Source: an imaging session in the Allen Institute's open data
# Three somatostatin cells whose visual responses follow arousal and gaze

For an hour, a resting mouse was shown 4,600 flashes of natural photographs. Three inhibitory neurons in its primary visual cortex let most of them pass, each giving a detectable response to only 12–14%. Every minute or two, however, the mouse shuffled a few steps. Its pupil widened and its eye often jumped to a new position. For the next twenty seconds or so, if the right picture happened to be on the screen, the same cells could answer flash after flash.

These cells look much less unreliable once the animal is taken into account. Image identity predicted a tenth or less of their flash-to-flash variation. Image, pupil and eye position together predicted 34–60%. The cells also ran against the familiar rule that neurons favour change: two of them responded about twice as strongly to a repeated picture as to its first appearance.

## The circuit and the experiment

Somatostatin-expressing (Sst) interneurons collect excitation from surrounding pyramidal cells and return inhibition, much of it to pyramidal dendrites. They are in turn inhibited by interneurons expressing vasoactive intestinal peptide (VIP). Other work shows that Sst cells favour strong, high-contrast input, whereas VIP cells favour weak input (Millman et al., 2020). When Sst cells are active therefore sets when this kind of feedback inhibition is available.

The cells here lay 275 µm deep, around lower layer 2/3, in a five-month-old male mouse. They carried the calcium indicator GCaMP6f and were imaged 31 times a second. Three cells were isolated, called A, B and C below. Other, mostly dimmer, labelled cell bodies were visible but were not measured.

The mouse had been trained to lick when a repeating image changed. On this day the spout was withdrawn and there was no reward. The eight images were relatively new, having been seen in three earlier sessions but not in the original training. Each flash lasted 250 ms and recurred every 750 ms. The image changed 350 times, and 204 flashes were omitted. Five minutes of grey screen came before and after, followed by ten showings of a 30-second film.

A response below is the percentage rise in fluorescence caused by a flash, excluding what lingered from the previous one. The resting signal includes a large background, so these percentages understate each cell's own change and cannot rank the cells. A response counts as detectable when it exceeds three standard deviations of the noise on a grey screen. An event is a sharp calcium rise, probably reflecting several spikes. Responses were locked to the flashes, reaching half their peak 95–190 ms after onset, depending on cell and image. Numbers given in threes refer to A, B and C.

## 1. Arousal alone leaves the cells almost silent

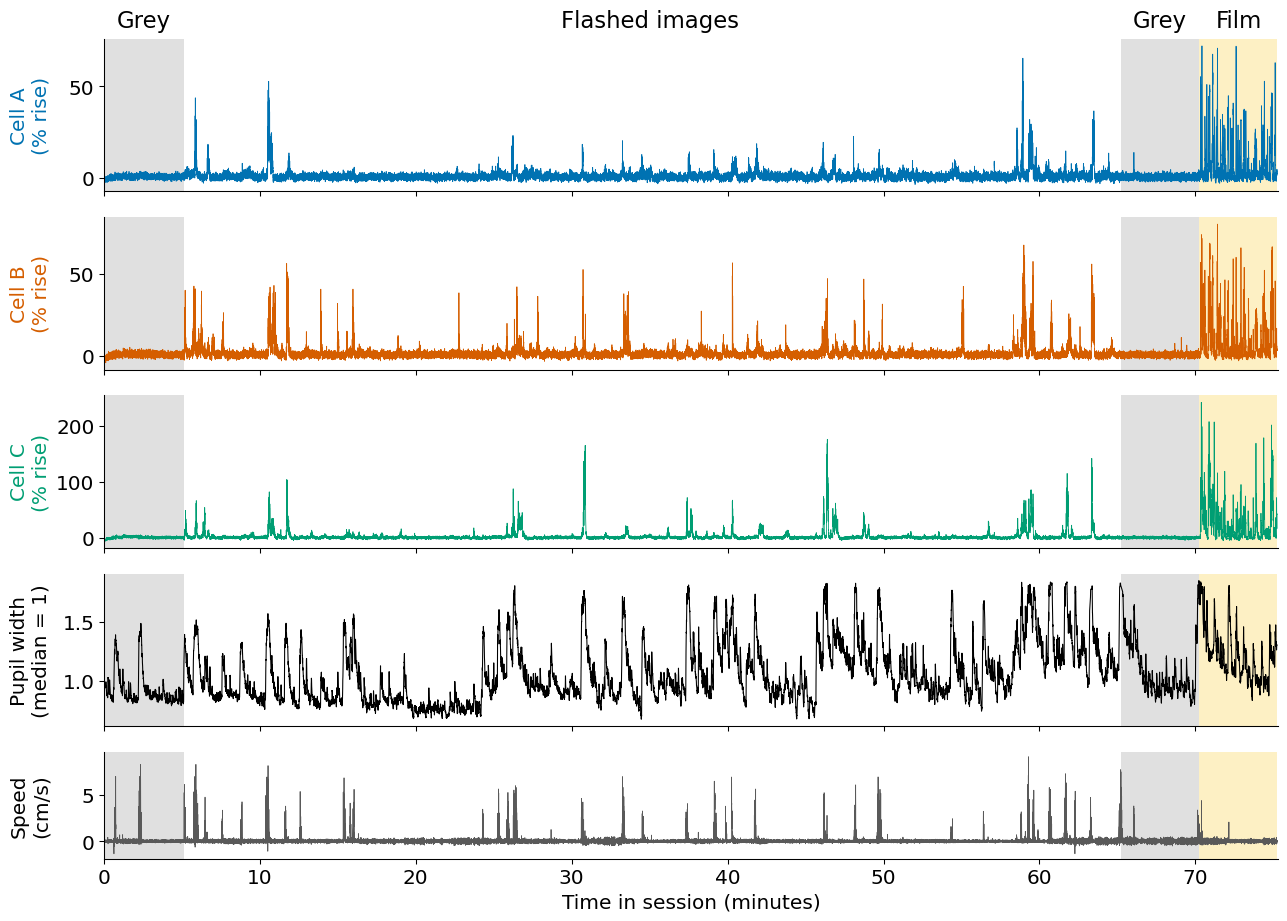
The figure shows the whole session, with the three cells above the pupil and running speed. In ten minutes of grey screen the cells produced three events between them, and C produced none. During the flashed images they produced 2.5, 4.5 and 9.3 events a minute, gathered into short episodes.

The mouse did rouse itself in front of the grey screen. It walked several times, and for 88 seconds its pupil was in the range that brought the largest visual responses. Those 88 seconds held a single event. The cells showed essentially no spontaneous counterpart of their evoked episodes.

This resembles the finding that locomotion recruits Sst cells during visual stimulation but has little effect in darkness (Pakan et al., 2016). It differs from a study in which locomotion raised Sst activity on a grey screen (Dipoppa et al., 2018). This mouse may simply have moved too little, and a low, steady firing rate would have escaped detection. The likely explanation for the silence is that these cells need substantial pyramidal input, which a blank screen does not provide.

## 2. Visual responses are roughly tenfold larger when the pupil is wide

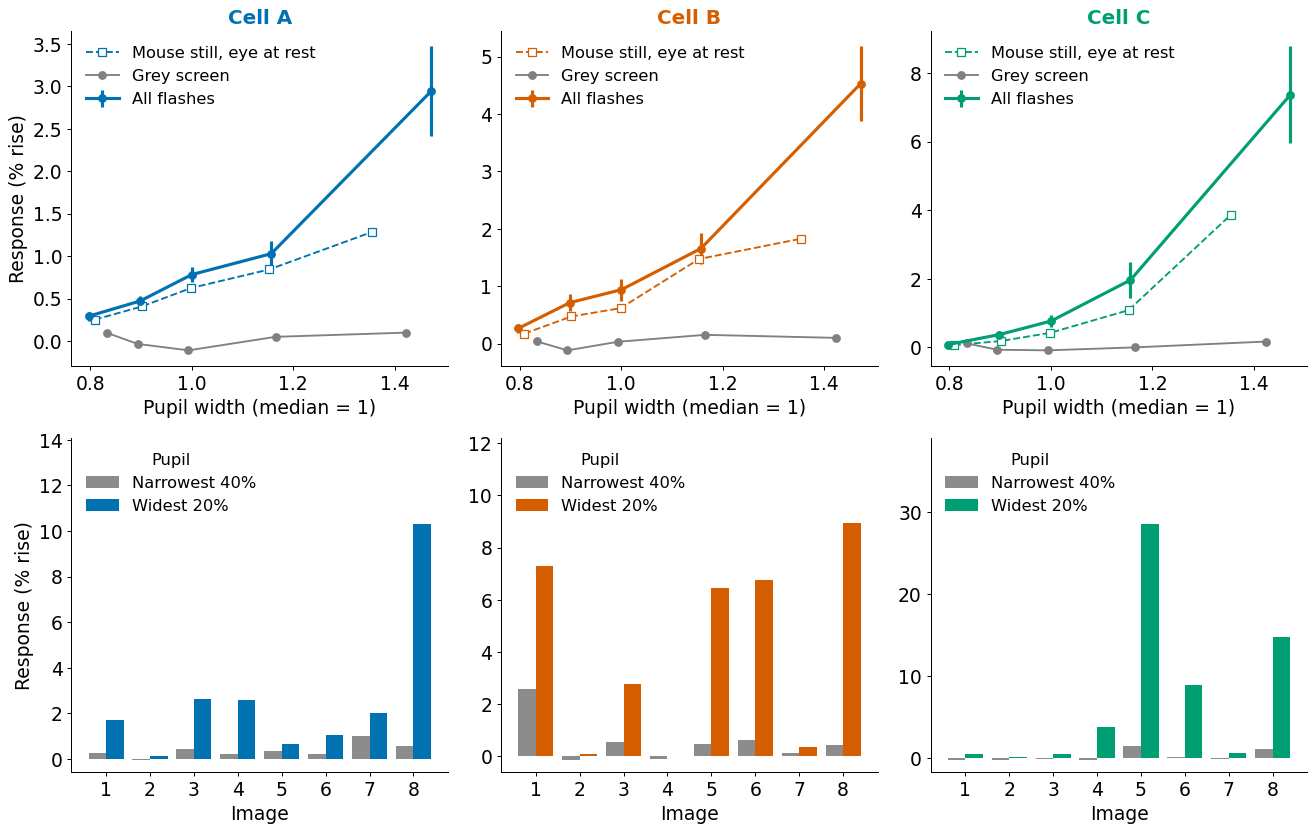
The upper panels show responses growing with pupil width, while the same measure on a grey screen stays flat. In the fifth of flashes with the narrowest pupil, responses averaged 0.1–0.3%, too small to fix an exact ratio. In the fifth with the widest they averaged 2.9%, 4.5% and 7.4%. None of 2,000 shifts of the pupil record in time produced a difference that large.

For a single picture the effect approached a switch. Cell A answered its best image on 2% of narrow-pupil flashes and 83% of wide-pupil flashes. Cell C went from 11% to 95%. Cell B was less dependent, going from 23% to 64%.

The lower panels show that the aroused cells remained selective. A preferred image 8, C preferred image 5, and B responded well to four images. Image 2 drove none of them at any pupil size. Each cell's pattern of preferences was nearly the same in the two halves of the hour (correlations of 0.93–0.99), and the pupil effect appeared in both halves.

Movement of the brain is an unlikely cause, because a wide pupil brought no response to grey, to omissions or to image 2. Stray light from the surrounding tissue is also insufficient, as its flash response with a wide pupil was only 8–15% of that in the cell bodies. That background, presumably mostly Sst dendrites and axons, itself responded three to four times more strongly with a wide pupil. It did so mainly when these three cells responded, however, so the increase could come from their own branches as easily as from other Sst cells.

A plausible mechanism is that arousal strengthens pyramidal responses and makes Sst cells more excitable, so that a modest increase in input carries them over threshold. The indicator favours bursts and probably exaggerates the change in firing. A wide pupil also admitted about three times as much light, a contribution this session cannot separate out.

## 3. Responsiveness outlasts movement by tens of seconds

The mouse moved in 43 bouts with a median length of five seconds, covering about 6% of the session. It never went much faster than 9 cm/s. Yet these brief bouts left a long aftermath.

During movement, responses averaged 3.2%, 4.1% and 5.8%. In the first five seconds after stopping they were similar or larger, at 3.3%, 6.7% and 11.7%. Between 10 and 20 seconds after stopping they were still 1.8%, 2.9% and 4.0%. After more than a minute of rest they had fallen to 0.3–0.6%. The bouts and the 20 seconds following them contained a quarter of the flashes but 59–77% of each cell's summed response.

The cells thus followed something slower than the legs. Once image and pupil were known, running speed added little to the prediction of a response. Sustained pupil dilations are known to accompany sustained activity in cholinergic axons in cortex (Reimer et al., 2016), which makes acetylcholine a reasonable guess for the lingering signal. But a second slow process was at work as well.

## 4. Some images work only when the eye is a few degrees from rest

The eye made 69 rapid horizontal jumps, typically of about 6 degrees, and 93% of them came within three seconds of a bout of movement. Afterwards it crept back towards its resting position, covering half the distance in roughly 20 seconds. The angles are approximate. An aroused mouse was therefore often seeing a slightly shifted picture.

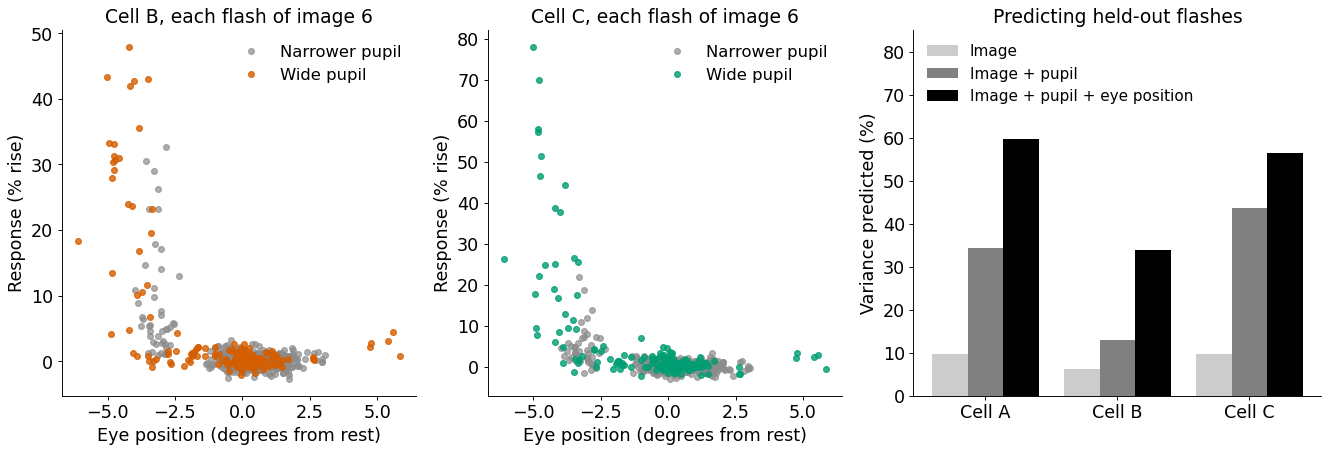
The first two panels show the clearest example, image 6. With the eye at rest, B and C all but ignored it, responding by 0.3% and 0.8% even when the pupil was wide. With the eye more than about 2.5 degrees to one side and the pupil equally wide, they responded by about 20% and 25%. The displacement also worked with a narrower pupil, giving 9% and 5%. This rests on 81 flashes in six separate episodes. Cell A gained nothing on these flashes, but with the same shift its wide-pupil response to image 8 rose from 4% to 21%.

The third panel generalises the result to stretches of the session held out from fitting. Image identity alone predicted 10%, 6% and 10% of response variance. Adding the pupil raised this to 34%, 13% and 44%. Adding horizontal eye position raised it to 60%, 34% and 56%. For cell B, eye position was much more informative than the pupil.

Eye position does not explain arousal away. With the mouse still and the eye within a degree of rest, responses rose from 0.25% or less at the narrowest pupil to 1.3%, 1.8% and 3.9% at the widest. These are the dashed lines in the arousal figure.

The probable mechanism is that a small rotation brings an effective patch of the photograph onto the receptive fields of a cell's inputs. In keeping with this, image 4 drove A and C best with the eye shifted the opposite way, though in only two episodes. Such cells would care about finer spatial detail than their reputation for broad pooling suggests. Receptive fields were not mapped, however, and image 8 benefited from shifts in either direction. Eye position might partly mark an aspect of brain state that the pupil misses.

## 5. Responses build with repetition in two cells, and omissions evoke nothing

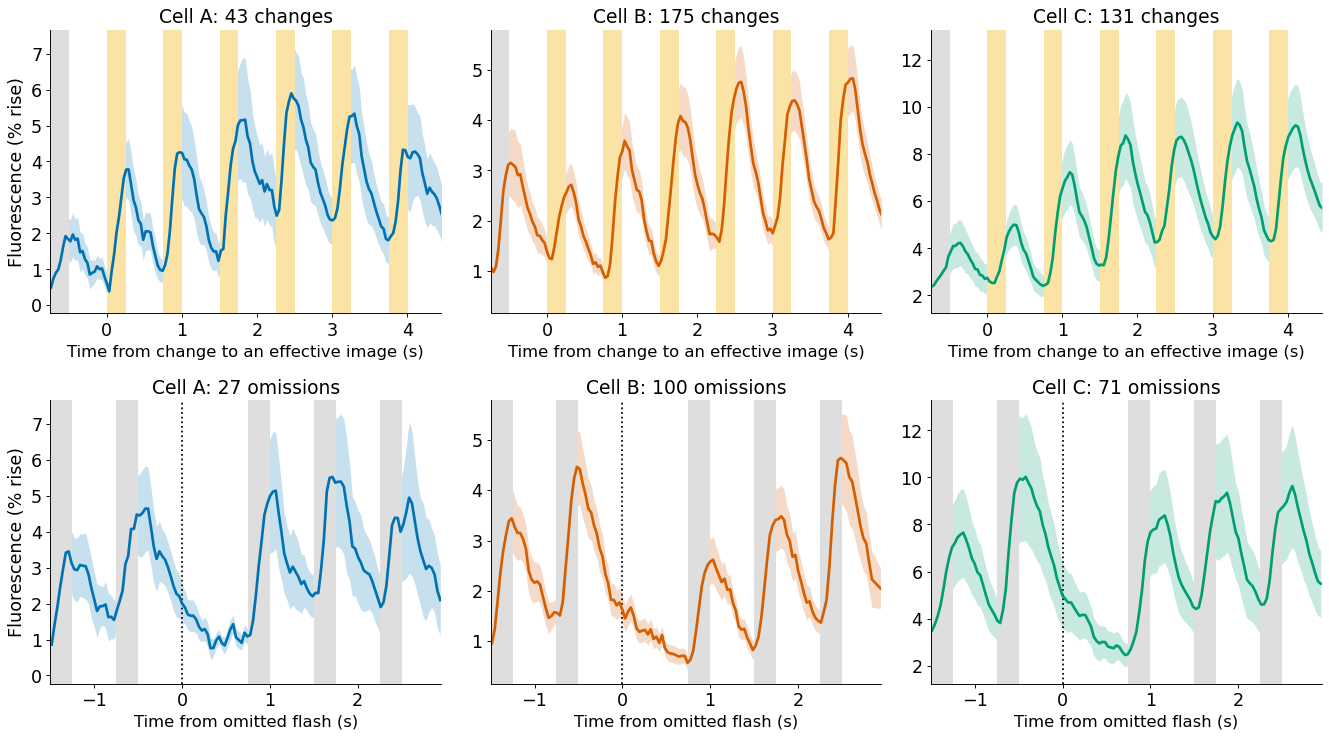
The upper panels follow each cell after a change to one of the images that drove it well, with flashes of the new image in yellow. The first flash evoked only 71%, 44% and 41% of the response to the third through sixth flashes. The 95% confidence ranges were 55–88%, 29–62% and 31–54%. Most of the growth was complete by the third flash, 1.5 seconds after the change. The extreme case was cell B with image 1, which gave 0.7% on first appearance and 5.3% on later repeats. It grew in 39 of 44 such sequences. For B's other three effective images the first response was 67% of later ones.

The changes did not cause this by waking the mouse. Its pupil was almost the same on first and later flashes, and bouts of movement were no more common just after a change. The effect was firm in B and C. With all eight images included, their first responses were 50% and 44% of later ones. With no movement nearby, the figures for effective images were 59% and 66%. In cell A the effect largely vanished under either condition, so it is doubtful there. The faint signal from the surrounding tissue showed no overall build-up, being 6–23% larger on the first flash.

Part of the build-up may carry over from one picture to the next. When the previous image had also been an effective one, the first response in B and C reached 65% and 56% of its later size. After an ineffective image it reached only 23% and 33%. Lingering fluorescence could account for the difference in C, however, and B showed no carry-over to image 1.

The lower panels show flashes omitted from runs of an effective image. None of the session's 204 omissions evoked an event in any cell, and fluorescence simply went on decaying. The longer gap set cell B back, reducing its next response to 62% of normal. A and C resumed at full strength.

Excitatory synapses onto Sst cells are known to strengthen during repeated use, producing delayed inhibition (Stachniak et al., 2023, in somatosensory cortex). That could explain the build-up, although it would need to persist across half-second gaps. Alternatively, a changed image may briefly recruit VIP cells, which are driven by novel images in this task (Garrett et al., 2020), and they may hold Sst cells down. Leftover calcium could also make the indicator more sensitive, but this fits poorly with C's full response after an omission. Build-up is not universal among Sst cells: under sustained high-contrast stimulation, only about a third sensitised and the rest declined (Heintz et al., 2022).

## 6. Five minutes of film match an hour of flashes

The cells were capable of much more than the photographs drew from them. During the film they produced 44, 46 and 124 events a minute, 10 to 18 times their rate during flashes. The film occupied a fifteenth of the session and accounted for 49–66% of each cell's summed event size. Typical events were only 1.1 to 1.5 times larger, so the main change was in how often they came.

This activity followed the film's content. Individual showings correlated with one another at 0.55–0.61, against about 0.2 at most when shifted in time. All three cells fell nearly silent between about two and five seconds into each showing. The mouse barely moved throughout, so locomotion is not needed for strong Sst activity.

Arousal explains part of the film's advantage. Average fluorescence above the grey-screen level was roughly eight to ten times that during flashes, and five to six times at matched pupil size. Against each cell's best image at matched pupil size, the advantage shrank to 1.5–2.2 times. Since a flashed image is present only a third of the time, no special preference for motion is required. Continuous input that keeps offering effective features, to cells whose responses can build over a second or two, may be enough. The film also came last, so the passage of time cannot be fully excluded.

## 7. Activity is rare, clustered and shared

Half of each cell's summed flash response came from just 2–6% of flashes. These were not scattered at random. After a detectable response, the next flash of the same image succeeded 61–78% of the time. After a failure it succeeded 4–5% of the time. Cell A once went 13 minutes of flashes without a sharp event.

The cells had only loosely similar image preferences, with correlations of about 0.3–0.4, but they fluctuated together. B and C, about 90 µm apart, had a flash-to-flash correlation of 0.46 once each image's average response was removed. A and B, 250 µm apart, had 0.38. A and C, 330 µm apart, had 0.27. Chance values rarely exceeded 0.1.

Accounting for pupil and eye position lowered these correlations to about 0.2–0.3. Departures from the average film response were more strongly shared, at 0.71, 0.68 and 0.42. This was partly because all three cells waxed and waned together, five- to eightfold from the weakest showing to the strongest. On the grey screen, where there was little but measurement noise, correlations were 0.13 or less.

The differences among the three pairs are too uncertain to show a dependence on distance. The simplest reading is that a common state enables all the cells, while local inputs decide which of them a particular picture recruits.

## What this suggests about the circuit

In this one mouse, strong Sst activity during flashed images came mostly when an effective picture met an aroused animal, and for some pictures only at a suitable eye position. In two cells it was further favoured by the picture having just been seen. With only three of the brighter, active cells measured, these are examples of what Sst neurons can do and give no estimate of how many do it.

Their effect on other neurons was not recorded, so its purpose is a guess. Inhibition with this timing would partly spare the first response to a new scene and then strengthen over the next second or two, especially when arousal had raised cortical activity. In layer 4, Sst responses are known to grow as a stimulus becomes familiar over days (Hayden et al., 2021), so the relative newness of these images may have contributed to the long silences. One session cannot separate that from the absence of a task. It does show that an average over this hour would describe the cells badly: they were usually close to silent, and intensely active for seconds at a time.

